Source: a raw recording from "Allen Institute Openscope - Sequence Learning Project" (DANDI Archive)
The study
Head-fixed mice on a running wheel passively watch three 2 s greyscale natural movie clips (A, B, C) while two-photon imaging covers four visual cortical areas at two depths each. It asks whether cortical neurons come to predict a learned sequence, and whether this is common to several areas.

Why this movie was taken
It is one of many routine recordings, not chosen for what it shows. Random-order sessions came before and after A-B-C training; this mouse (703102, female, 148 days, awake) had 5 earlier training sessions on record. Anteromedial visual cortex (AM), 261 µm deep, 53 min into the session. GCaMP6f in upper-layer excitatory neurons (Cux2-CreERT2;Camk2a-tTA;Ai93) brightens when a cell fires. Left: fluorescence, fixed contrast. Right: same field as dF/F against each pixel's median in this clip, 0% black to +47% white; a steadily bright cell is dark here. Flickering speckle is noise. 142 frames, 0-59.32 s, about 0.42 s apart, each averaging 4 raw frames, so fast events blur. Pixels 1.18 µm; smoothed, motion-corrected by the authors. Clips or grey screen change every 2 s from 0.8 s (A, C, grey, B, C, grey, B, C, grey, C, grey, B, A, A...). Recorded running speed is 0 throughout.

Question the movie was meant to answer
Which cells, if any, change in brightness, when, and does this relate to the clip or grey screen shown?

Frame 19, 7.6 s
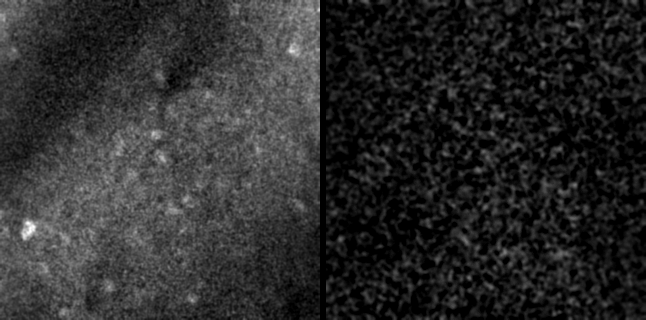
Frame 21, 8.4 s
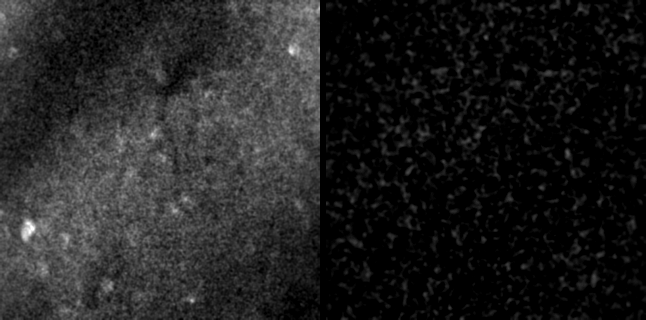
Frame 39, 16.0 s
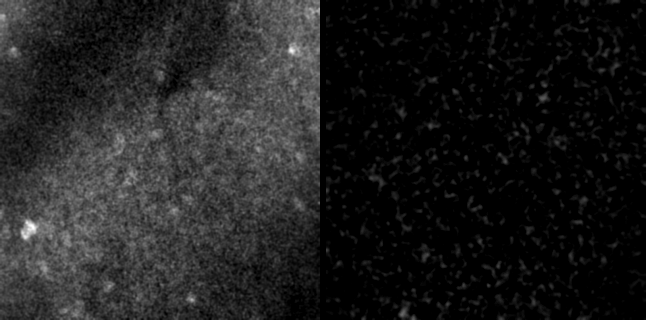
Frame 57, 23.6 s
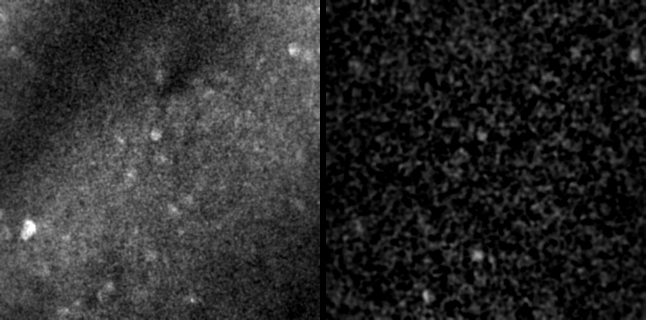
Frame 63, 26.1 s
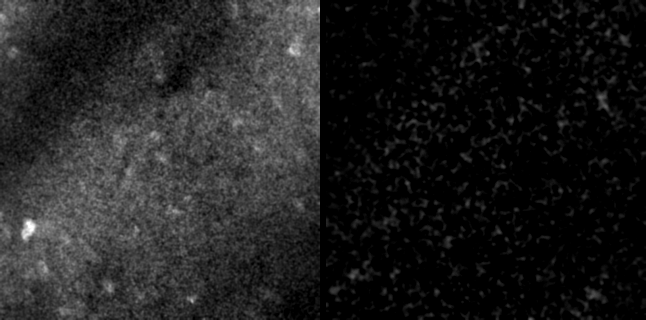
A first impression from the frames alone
One lower cell repeatedly starts firing 1.4-1.9 s into grey, just before a clip begins. Frames: one position rises at 22.7 s (1.9 s into grey), 44.2 s (1.4 s) and 48.4 s (1.6 s). A faint patch at the same position is present at 6.7 s (1.9 s into grey). The notes describe the strong events separately but do not combine them. Each of these greys was followed by B. It is not clearly raised at 18.5 s, late in a grey followed by C. Because order is random, foreknowledge of B itself is unlikely. Possible causes are a slow response to grey or clip offset, interval timing of the regular 2 s switches, or general expectation of a clip. Chance is also possible with seven greys.

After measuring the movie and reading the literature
One visual neuron active around blank-screen ends
One neuron in a mouse's higher visual cortex fired strongly during or at the end of three of seven two-second blank screens, and very probably the same neuron did so in one of seven a day later, which resembles published late-blank activity that was not attributed to prediction.

Chosen after the fact from one minute, a cell like this is unremarkable: among 56 cells, one at least as concentrated in late grey as the field's best is expected by chance (p 0.56). What follows concerns one cell only.

In this awake, motionless mouse an upper-layer cell in area AM, dark at rest, brightened strongly at three of seven 2 s greys and weakly at two more. All three strong bursts began at least 1 s into grey and none in the 24 clips (p 0.007). Two of three began securely before the switch (p 0.021). The third, at 22.7 s, may include the first moments of clip B. Motion, saturation, repeated frames and neuropil subtraction do not explain the events. Averaging four raw frames leaves each onset uncertain by about one frame, and centre-labelled times weaken the share test to p 0.06-0.11.

The next day's movie shows the same tissue. Local matching found the cell's place independently of its activity (r 0.91), and 21 matched cells kept their stimulus profiles across days (mean r 0.43 against 0.08, p 0.001). There the cell burst strongly in one of seven greys, weakly at one grey-to-A boundary, marginally in a third, and was silent in four. Its activity was again concentrated in grey at 1 s or later (78%, p 0.007; highest of 55 cells). By burst start, however, none of two fell there: one began 0.64 s into grey, one at the switch to A. So a grey preference partly repeats; a late start does not.

On day 1 all five grey-to-B transitions held an event, counting weak ones, and neither of the others did (p 0.048). On day 2 one of three did (p 0.31). Pooled, the association remains at p 0.044, and dependence on a preceding B at p 0.012, but both are post hoc and rest on few events. With random order, foreknowledge of B is not a plausible cause.

I infer a delayed, unreliable response to clip offset or to time in grey (about 55%). The cause is untested. Expectation of a regular switch cannot be separated, because every grey here lasts 2 s. Chance remains a serious rival (about 22%).

The kind of response is known. In mouse V1 a population ramping to the end of grey existed before training and did not change with it (PMC10849505). In medial visual cortex of passive mice, 17-24% of excitatory cells ramp up before stimuli in the main paradigms, including in naive animals (PMC13496207). No paper on this dataset was found. What is left as new is one AM cell seen on two days. Whole-session histograms would settle it.

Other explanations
1. Chance alignment of sparse bursts, about 22%. For: 5 qualifying bursts in two minutes, post hoc choice, best-of-field p 0.56, no excess of such cells in any of five movies (p 0.06-1.0), 0 of 2 late starts on day 2. Against: grey concentration recurred in a position-defined cell.

2. Expectation of the 2 s switch or of any clip, about 7%. For: timing, trained mouse. Against: 6 of 14 greys without an event; no strong start late in any clip; closest papers find ramps before training. Not testable: every grey in these two movies is single and 2 s.

3. Foreknowledge of B, under 2%, on the grounds that order is random. Statistics do not exclude an association: day 1 five of five grey-B against 0 of 2 others, counting weak events (p 0.048); day 2 one of three (p 0.31); pooled post hoc p 0.044, carried mainly by day 1.

4. Previous-clip dependence, a modifier of the main reading. After B: day 2 the three largest values (p 0.029), day 1 one grey only (p 0.29), pooled post hoc p 0.012, four greys after B in all, uncorrected.

5. B-onset response or clock offset, about 6%. Could explain 22.7 and 6.7 s only. Against: the 44.2 s rise is 0.6 s early; no response to B after A or B. The clock check was broad (peak -0.4 to 0 s day 1, +0.4 s day 2) and does not settle it.

6. State, pupil or eye movement, about 6%. No pupil data; running zero.

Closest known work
Nearest: PMC10849505 (opened, passages read). Mouse V1 layer 2/3, passive grating sequences with 800 ms grey: 'a second population of cells' ramps 'leading up to the end of the 800 ms gray period'; it 'looks like it anticipates the onset of the next sequence' but is present at baseline and does not change significantly with training. Same: upper layers, passive, late grey. Differs: V1, gratings, 0.8 s, fixed sequences, cells not tracked across days.

PMC13496207 (opened, passages read): layer 2/3 of medial visual area PM and PPC, passive audio-visual stimuli with grey intervals. 17-24% of visual-area excitatory cells are 'ramp-up' in the main paradigms (43% with extended intervals), also in naive mice, read as relaxation. Differs: PM not AM, brief gratings plus tone, gradual trial-averaged ramps.

PMC7043888 (opened, passages read): VIP cells ramp between familiar images; excitatory cells sometimes respond after stimulus offset. Differs: task, mainly VIP.

PMC12094227 (abstract opening only): firing ramps between images and through omissions. Differs: task, spikes.

Left as new: only one AM cell with sparse bursts around 2 s greys between natural clips, seen on two days.

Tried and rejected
- Anticipation of clip B: day 1 p 0.048, day 2 p 0.31, pooled p 0.044. Rejected because order is random, not by the statistics.
- Late START on day 2: 0 of 2 bursts. This narrowed the claim from 'late grey' to 'grey or its end' for day 2.
- A field-wide late-grey population: not above shifted traces in any of five movies (p 0.06-1.0); share not stable across 21 matched cells.
- Neuropil subtraction making the events: same three day-1 bursts and both day-2 bursts without it, though day-2 starts move by one frame.
- Motion, repeated frames, saturation: none at the events.
- Averaging and excerpting: each frame averages 4 raw frames (0.42 s), so onsets are uncertain by about a frame, and whether times mark frame start or centre moves p from 0.014 to 0.06-0.11 on day 1. A 59 s excerpt can create an apparent pattern from few bursts. Smoothing and motion correction would not make isolated cell-shaped events. A cell just above or below the plane cannot be excluded.
- Clock error: check not decisive. Light leak as a clock: not separable from neuropil.
- Training movie: local match r 0.48, no activity at candidates; untested, not negative.
- Day-2 neighbour 14 px away: fires at other times.

